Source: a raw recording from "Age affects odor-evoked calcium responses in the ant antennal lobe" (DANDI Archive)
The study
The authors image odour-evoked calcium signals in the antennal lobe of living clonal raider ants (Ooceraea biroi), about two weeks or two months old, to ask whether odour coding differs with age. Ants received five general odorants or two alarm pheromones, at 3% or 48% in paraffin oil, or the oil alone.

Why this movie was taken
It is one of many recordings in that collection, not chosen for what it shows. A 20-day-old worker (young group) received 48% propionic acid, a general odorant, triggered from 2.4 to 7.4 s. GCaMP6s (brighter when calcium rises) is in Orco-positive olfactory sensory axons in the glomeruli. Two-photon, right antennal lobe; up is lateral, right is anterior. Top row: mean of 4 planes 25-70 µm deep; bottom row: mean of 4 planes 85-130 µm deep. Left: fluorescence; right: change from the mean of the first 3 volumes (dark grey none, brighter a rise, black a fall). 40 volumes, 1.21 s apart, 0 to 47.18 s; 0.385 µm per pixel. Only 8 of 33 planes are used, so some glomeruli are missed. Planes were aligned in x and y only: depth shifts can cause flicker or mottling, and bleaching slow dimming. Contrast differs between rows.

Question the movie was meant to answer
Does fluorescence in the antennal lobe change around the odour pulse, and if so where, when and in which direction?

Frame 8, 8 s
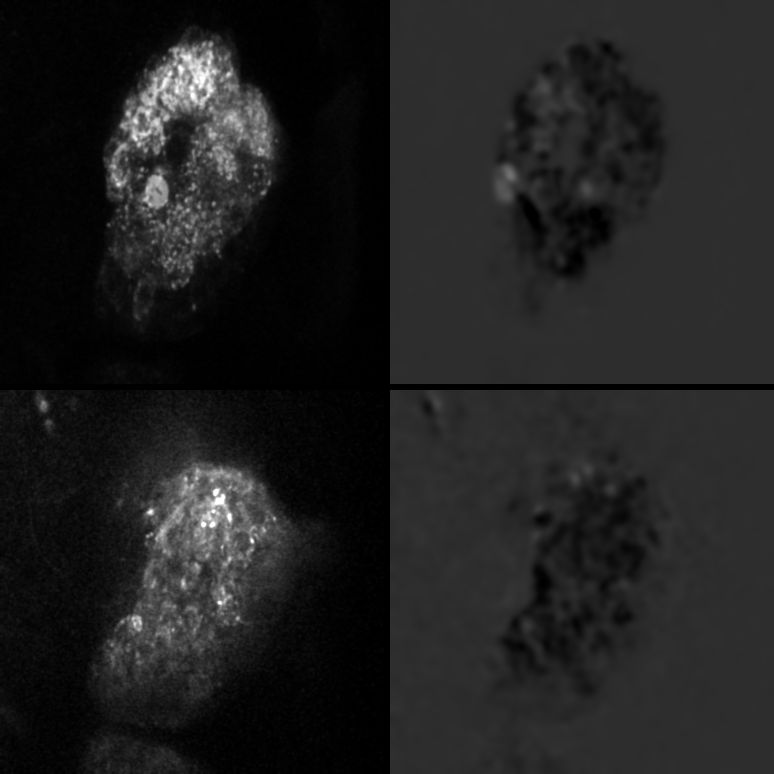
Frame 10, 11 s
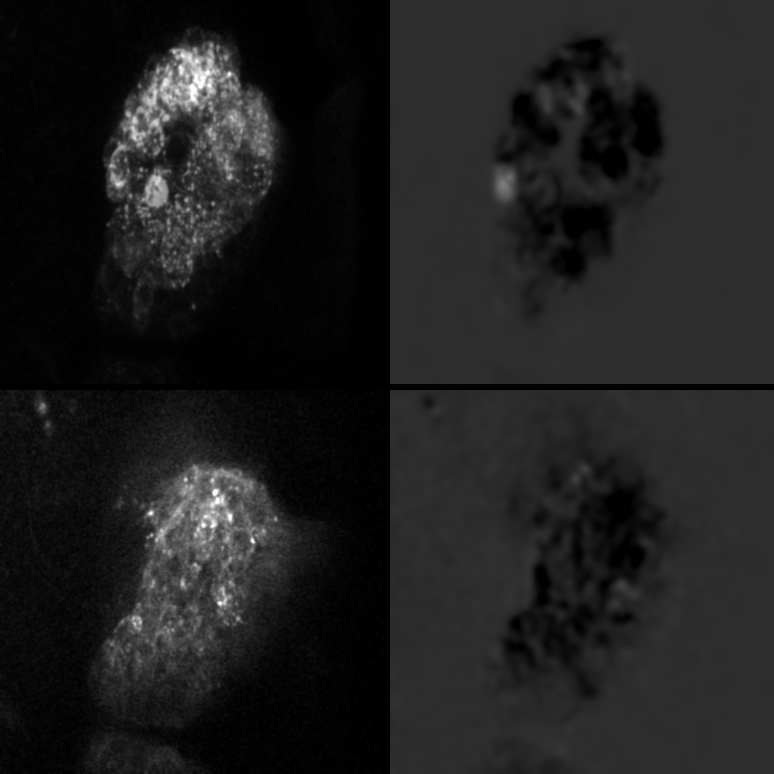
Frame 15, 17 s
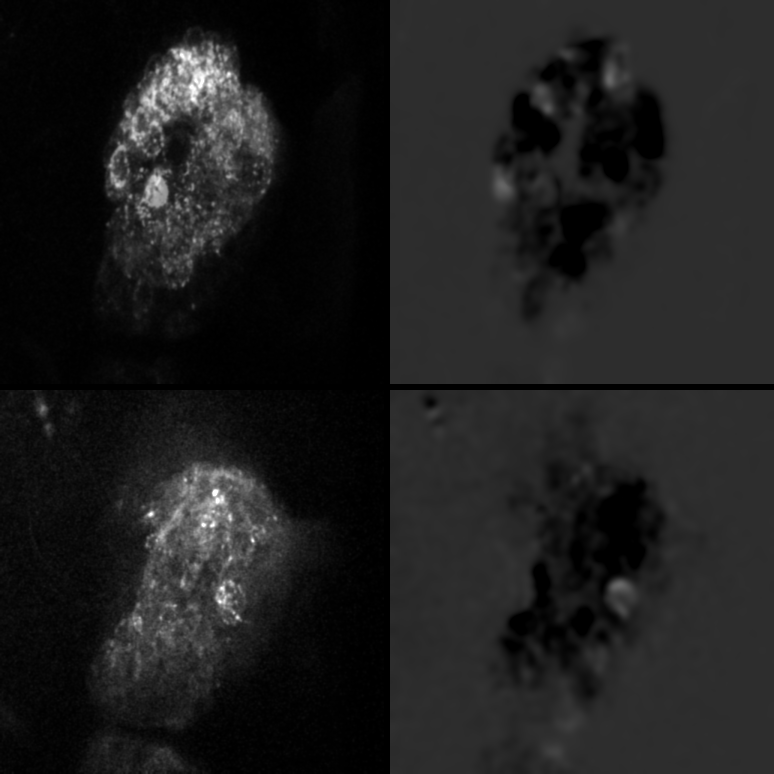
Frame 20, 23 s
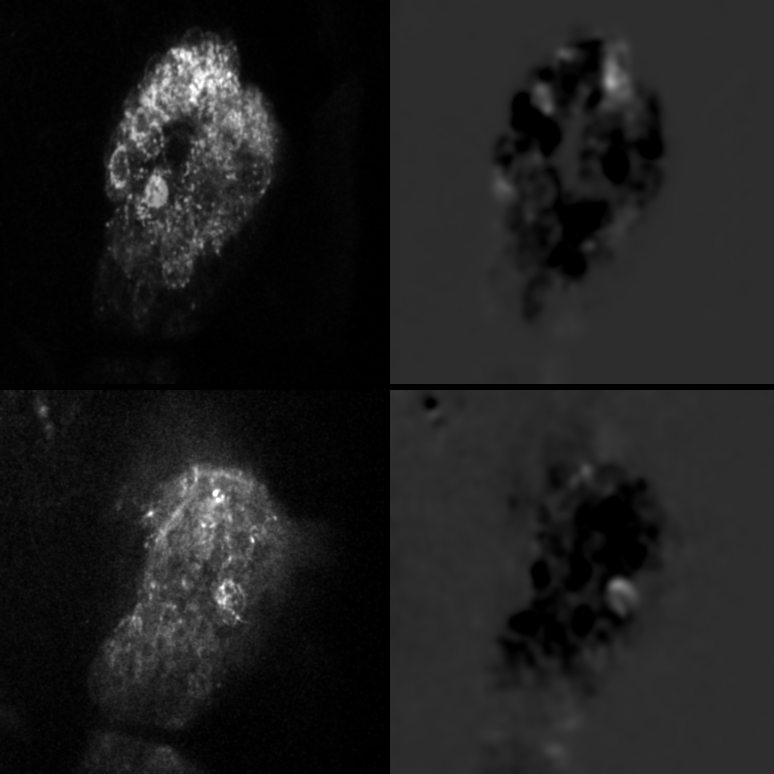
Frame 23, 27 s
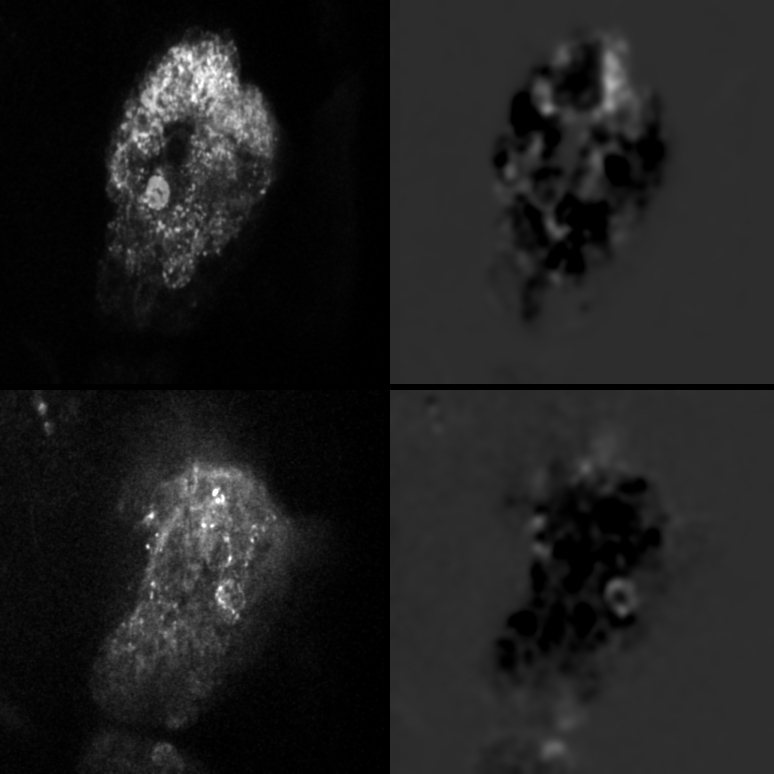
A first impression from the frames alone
Odour-linked, glomerulus-sized falls in sensory-axon fluorescence that outlast the pulse and then recover. Seen: the change map is almost flat at 5 s. Patchy falls start at 6 s, in the same volume as the posterior rise. They merge into rounded patches by 10-11 s, deepen until about 23 s while most fine structure is kept, and many later recover. Earlier notes report medial axons nearly 40% down and similar falls in a second propionic acid recording from this ant. Established: GCaMP6s here sits in the input axons, and in flies odours can suppress tonic firing and GABA can restrain terminals. Inference: a strong acid odour may mainly reduce resting calcium in many Orco channels. Acid acting on the sensor or a repeatable displacement are alternatives.

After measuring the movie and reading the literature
Ant smell-nerve endings dim after propionic acid
In all four recordings examined, from three young ants given strong propionic acid, the calcium-reporting glow of smell-nerve endings in the upper part of the ants' smell centre fell by about a fifth to three-tenths within 20 seconds and then partly or almost wholly recovered, but whether calcium itself fell, rather than the acid affecting the dye, is untested.

The tests that would decide the cause could not be run: no oil-only, 3% acid or non-acid general odorant at 48%, no full 33-plane registration and no pH control was available. What follows is a confirmed fluorescence change with an untested cause.

Olfactory sensory axons fill the ant's glomeruli, and odours are usually mapped there by what brightens. After 48% propionic acid the main event in the shallow planes is the opposite, in 4 of 4 recordings from 3 ants: median troughs of -19.5 to -29.4% at 15.7-19.4 s. In the main movie the fall is -2.4% at 4.8 s, -5% at 6 s and -19% at 11 s, and medial axons lose about 38%. Between 49% and 88% of patches per recording fall below -15%. Recovery is near complete for the lobe mean in ant A, partial in ants B (-17%) and C (-6%); only 38-48% of the deepest pixels in ant A return above -10%. Deep planes do not recover.

Movement is not a full account but is not excluded. At 10-12 s, texture correlates 0.93-0.94 with baseline in three recordings and 0.84 in the repeat, while the ethanol trial, a true displacement, gives 0.55. Yet that displacement alone produced a -25.7% fall, and in 2 of 4 acid recordings deeper falls go with lower texture correlation. Averaging four planes could mask a small depth shift. Bleaching is real in this ant (about -22% with 4-methyl-3-heptanol), but would not reverse, and pixels chosen in the repeat go from -32% to -6% in the main movie.

The pattern is patchy. One glomerulus changes by no more than about 6% until 22 s, though it dips 9% in the repeat. Shallow trough maps agree between the two trials of ant A (r = 0.78, null maximum 0.43); the alarm pheromone map does not (0.12), but that is one moving recording. Maps were not compared between ants.

I put about 50% on lowered resting calcium in many Orco terminals, and 25% on acid acting on the sensor. Flies show odour-closed receptors that lower terminal GCaMP, and long chloride entry in terminals, with acetic acid driving chloride entry in antennal Orco neurons. Neither mechanism was tested here.

The source paper reports a very small negative deflection to propionic acid in two glomeruli. New, in what I could read, is the wide extent, the slow partial recovery and the repeat in place in one ant. Its figures and the earlier ant paper could not be opened, so this is best filed as a new case of known inhibition, pending oil and pH controls.

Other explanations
1. Acid acting on the sensor or tissue, about 25%. For: all 4 cases are the acid; slow onset and recovery fit; GFP-type sensors dim when acidified (established knowledge); protonated short-chain fatty acids acidify cells (PMC12338859, abstract only). Against: neighbouring areas brighten and one glomerulus is little changed (measured in ant A only); air is aimed at the antennae and the brain is perfused with buffered saline. Untested, and selective acidification would fit.
2. Depth or tissue displacement that repeats, about 15%. For: planes aligned in x and y only; the mask picks pixels bright at baseline, so any shift tends to lower them; the ethanol displacement alone gave -25.7%; depth of fall tracks texture loss in 2 of 4 recordings. Against: texture correlation 0.84-0.94 at 10-12 s versus 0.55 in ethanol; at about 18 s 72% of pixels are below -15% and 2% above +15%.
3. Bleaching or slow drift, about 5% for the shallow transient; a live explanation of the deep loss. The same ant dims about 22% with 4-methyl-3-heptanol, but bleaching does not reverse in the same pixels.
4. Air-flow, humidity or solvent, about 5%. No oil trial was measured. Against: 4-methyl-3-heptanol was delivered through the same olfactometer without this time course; the authors confirmed a constant baseline with oil before continuing.

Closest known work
Nearest opened: PMC11265976 (source paper; same data and odour): very small negative deflections in two focal glomeruli. Left as new: a wide shallow fall with partial recovery in 4 of 4 recordings, and its repeat in place in one ant.
Nearest in kind, opened: PMC6957311: Drosophila, odour-specific chloride entry in OSN terminals on top of weaker global inhibition, strongly outlasting the stimulus (the authors caution about sensor kinetics); acetic acid gave strong chloride entry in antennal Orco neurons without significant calcium responses. Differs: fly, chloride rather than calcium, acetic rather than propionic acid.
PMC5676773 (opened): inhibitory odours close constitutively open receptors and lower firing, confirmed by GCaMP6m in glomeruli. Differs: fly, chosen OSN types, no acids in the passages read.
PMC6660600 (opened): odorant inhibition of mosquito receptors and antennal neurons; no acids in the passages read, no glomerular imaging.
PMC12338859 (abstract only): acidification by short-chain fatty acids.
PMC13733831 (opened, short record, no match): spontaneous activity in developing ant OSNs.
PMC10334690 (earlier ant imaging study cited by the source): not in the open collection; it could already report falls.

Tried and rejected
Rejected: duplicated frames (checked in the movies whose output was shown) and saturation (about 0.05%); sideways displacement at 10-12 s in the main movie; bleaching as the whole cause of the shallow fall; chance similarity of shallow trough maps in ant A.
Not rejected: repeatable depth motion, acid on the sensor, bleaching of deep planes.
Projection and excerpting: the panels average 4 planes 15 µm apart, from 8 of 33. Averaging cannot itself make a fall, but it mixes glomeruli, hides which depth dims, and can preserve texture partly through a small depth shift. The -25% black limit of the change panel exaggerates how uniform the falls look; I therefore measured the intensity panels, themselves compressed 8-bit copies of the raw data.
Unreliable: tissue at the lower edge as reference (dim, noisy); onset from the steepest single-volume drop (picked 1.2 s in the repeat). Not compared: maps between ants.

